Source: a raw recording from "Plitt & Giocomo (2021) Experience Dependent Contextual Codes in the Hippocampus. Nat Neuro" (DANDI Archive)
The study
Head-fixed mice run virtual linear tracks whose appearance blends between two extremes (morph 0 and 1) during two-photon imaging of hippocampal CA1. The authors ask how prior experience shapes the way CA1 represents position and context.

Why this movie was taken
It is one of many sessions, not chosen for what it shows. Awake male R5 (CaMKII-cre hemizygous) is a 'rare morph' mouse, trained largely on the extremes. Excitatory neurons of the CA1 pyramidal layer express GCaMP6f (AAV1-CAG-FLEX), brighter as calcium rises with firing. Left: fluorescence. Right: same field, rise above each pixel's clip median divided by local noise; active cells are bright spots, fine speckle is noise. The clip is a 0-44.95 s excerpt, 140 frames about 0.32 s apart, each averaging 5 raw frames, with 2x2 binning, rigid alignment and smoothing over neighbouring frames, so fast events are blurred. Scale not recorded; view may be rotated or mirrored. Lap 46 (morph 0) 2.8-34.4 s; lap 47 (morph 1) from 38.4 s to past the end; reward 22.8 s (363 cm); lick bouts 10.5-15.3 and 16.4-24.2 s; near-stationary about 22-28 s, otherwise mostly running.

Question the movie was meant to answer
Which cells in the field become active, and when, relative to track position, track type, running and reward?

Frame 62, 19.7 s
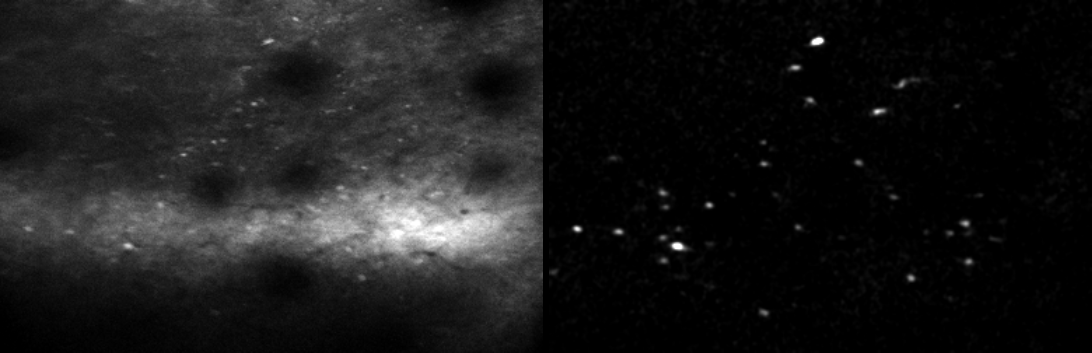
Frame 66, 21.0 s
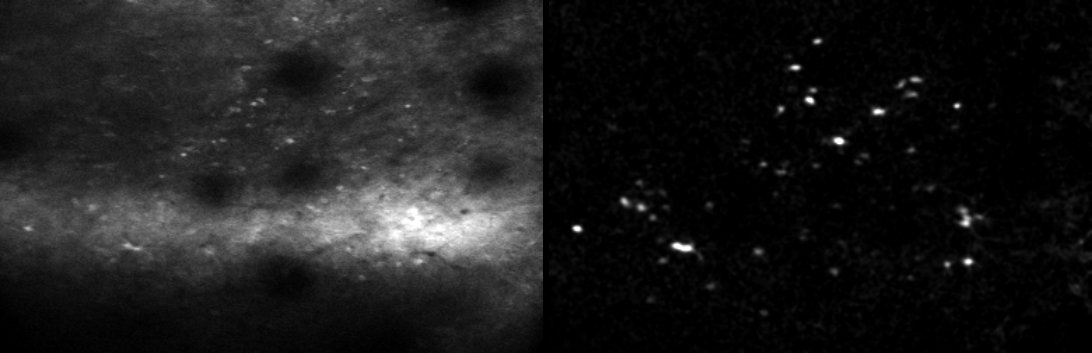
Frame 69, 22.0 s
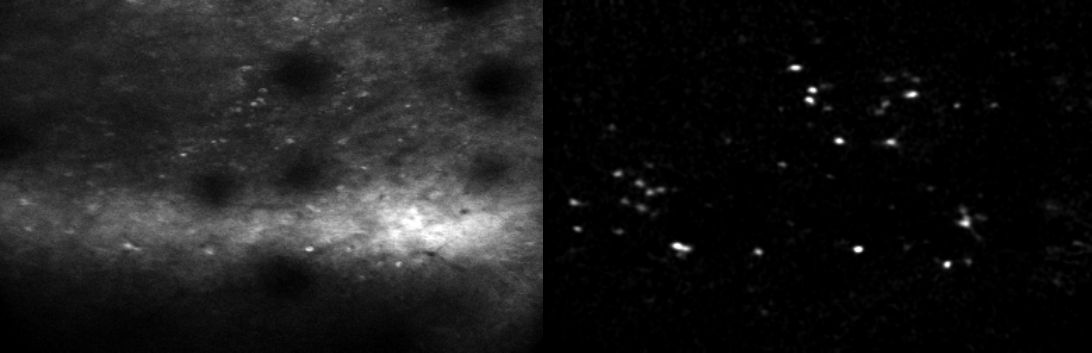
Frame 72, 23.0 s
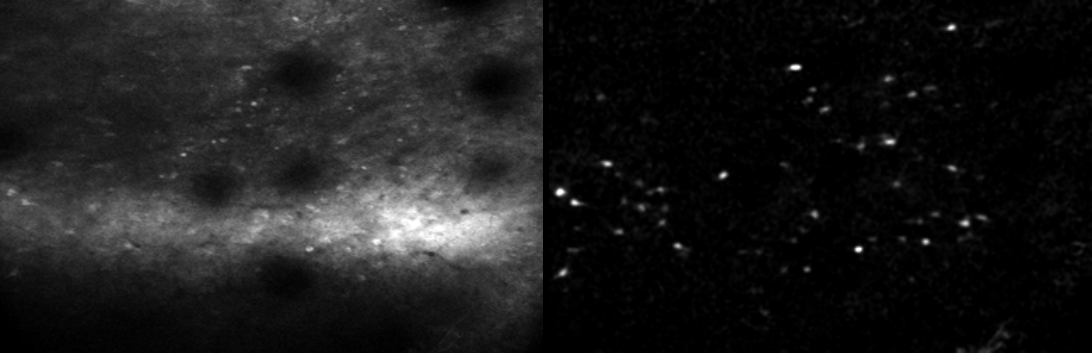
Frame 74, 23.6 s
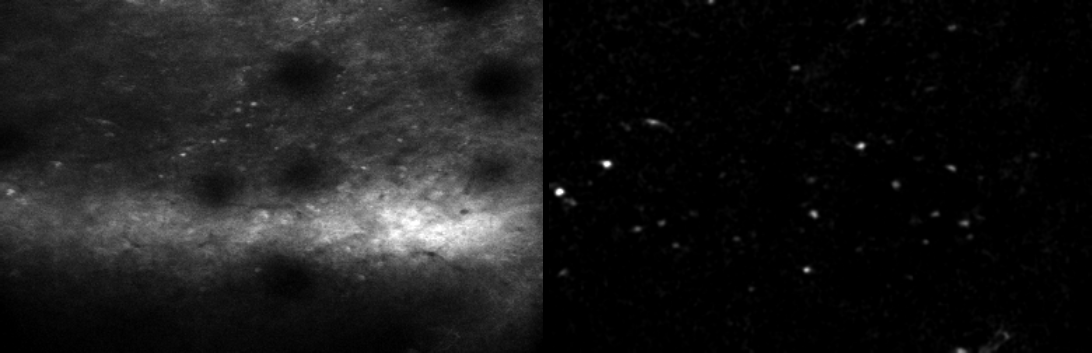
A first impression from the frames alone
A cell from the reward approach fires again during and after the stop. A source at one band position is visible from 17.8 to about 21.7 s in the slow approach. It is not evident at 24.3 s, then appears at the same position at 25.5, 28.1, 29.4 and 30.7 s. The notes treat the stop group as other cells, but this position matches an approach cell. Inference: it may be a reactivated approach cell, which is what awake replay would need, or a cell with a field around the reward that resumes firing when licking ends.

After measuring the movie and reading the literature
Reward-approach cell pauses, then fires again
One spot in a mouse's hippocampus, probably a single cell, lit up as the mouse neared its reward, went dark for about three seconds, then lit up weakly while the mouse stood still and strongly around the time it set off; with one stop to look at, the cause cannot be told.

Two tests that would explain this firing cannot be run: several passes through the same stretch of track, and field potentials or sequence decoding. What follows is one spot at one stop.

The first reader's observation holds. The spot rises at 17.5 s, peaks twice during the slow approach and is near baseline from about 23 to 25 s. A weak event follows at 25.2-26.5 s and a strong, double-peaked one at 27.8-31.4 s. It is dark in the rest of the clip.

Whether it is one cell is likely, not shown. Its centre shifts 1.2-2.2 px between epochs. The tissue stretches smoothly when the mouse stops, which explains 0.9-1.2 px, and the spot's left edge moves by about that amount. Its right edge moves further, and correcting for motion leaves 14-19% unexplained, against 8-9% between halves of one epoch. Other sources are mixed: of 12, eight shift with the tissue and four against it. I put one cell at about 70%.

The timing is less clear than it looks. The mouse is listed at 366 cm from 24 to 30 s, and mean speed is 4 cm/s at 28-30 s. The weak event is in the stop, the 28.5 s peak comes before any listed displacement, and only the 30.4 s peak is clearly in running. A field spanning about 300-385 cm, quieter around reward, is my preferred reading at about 50%. End of licking, preparation to run, and reactivation remain open.

Replay predicts extra approach cells in the stop. One of 53 approach sources re-fired, against 2.7 expected by independent overlap; at restart it was 5 against 4.5. In seven stops of four other movies, none exceeded expectation, though several had almost no stop events. This fails to support replay; the numbers are too small and the null too crude to exclude it.

Could processing produce it? The dark gap and return are in both panels, so the noise-scaled display did not make them. Averaging five raw frames and 1-2-1 smoothing blur onsets by several tenths of a second and would hide ripple-scale bursts. Rigid alignment leaves the stretch, which could fake a small shift or mask two cells. Depth drift was not measured and might alter the footprint. The 45-s excerpt leaves a single pass.

The nearest paper opened, PMC13400744, already reports CA1 place cells coding location during immobility. The source paper was not available. Only this single instance is new.

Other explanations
1) Two overlapping or stacked cells, ~30% (overlaps with the other readings, since it concerns identity). For: approach footprint wider on the right, unexplained share 0.14-0.19 after motion against 0.08-0.09 within epochs, second component 259 against ~150 noise after the best motion scaling. Against: left edge moves with the tissue, similar pointed tail by eye. 
2) Awake reactivation in the stop, ~12%, chiefly the weak 25.2-26.5 s event. For: mouse stationary, cell used seconds before. Against: 1 of 53 approach sources re-fires against 2.7 expected; a 3-s epoch is long for ripple bursts (established knowledge). The null is crude: mostly one onset per source (179 of 214), and decaying sources cannot give a new onset. 
3) A cell tied to the end of licking (24.2 s) or to preparing to run, ~15%; not separable with one stop. 
4) Display or motion artefact as the cause of the second glow, ~5%: see processing check in the full report.

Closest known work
Nearest opened: PMC13400744 (passages). CA1 place cells in head-fixed mice keep coding location in awake immobility, and ripple reactivations cluster around the reward zone. Same: firing while stationary near reward. Differs: electrode recordings, imposed stops, many cells. 
PMC12229899 (passages): reward-relative CA1 sequences over-represent ~50 cm before to ~70 cm after reward-zone start. Same: a field spanning reward. Differs: many laps and moved rewards. 
PMC12229891 (passages): CA1 GCaMP6f goal-referenced cells aligned to post-reward running starts. Differs: treadmill belt, many laps. 
PMC5697915 (passages): awake replay just after arrival or before departure prefers the current trajectory. Differs: place-cell events selected by multi-unit activity. 
PMC7023678: could not be opened. 
Left as new: only this single instance; nothing general.

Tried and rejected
Two-cell verdict from raw centroids and NMF: weakened once tissue stretch was measured, not overturned. Phase correlation gave near-zero shift but was not tested with an injected shift. 
Slope test does not settle identity. Of 12 other sources, 8 have positive and 4 negative slopes against tissue motion; of those with |r|>0.7, three are positive (2.1, 2.2, 3.5) and one negative (-3.7). My first draft named only agreeing ones. 
Unselected list: the 4 other sources active in the approach and again at restart leave 0.2, 0.9, 1.4 and 2.6 px after motion; the target's 0.4-1.0 px lies inside that range, but these may themselves include neighbours. 
First re-firing count split saturated spots and was replaced. rec_15970260 gave 567 sources, probably some noise. 
My first draft said the strong event fell at or after the return of running; the listed positions do not show that.

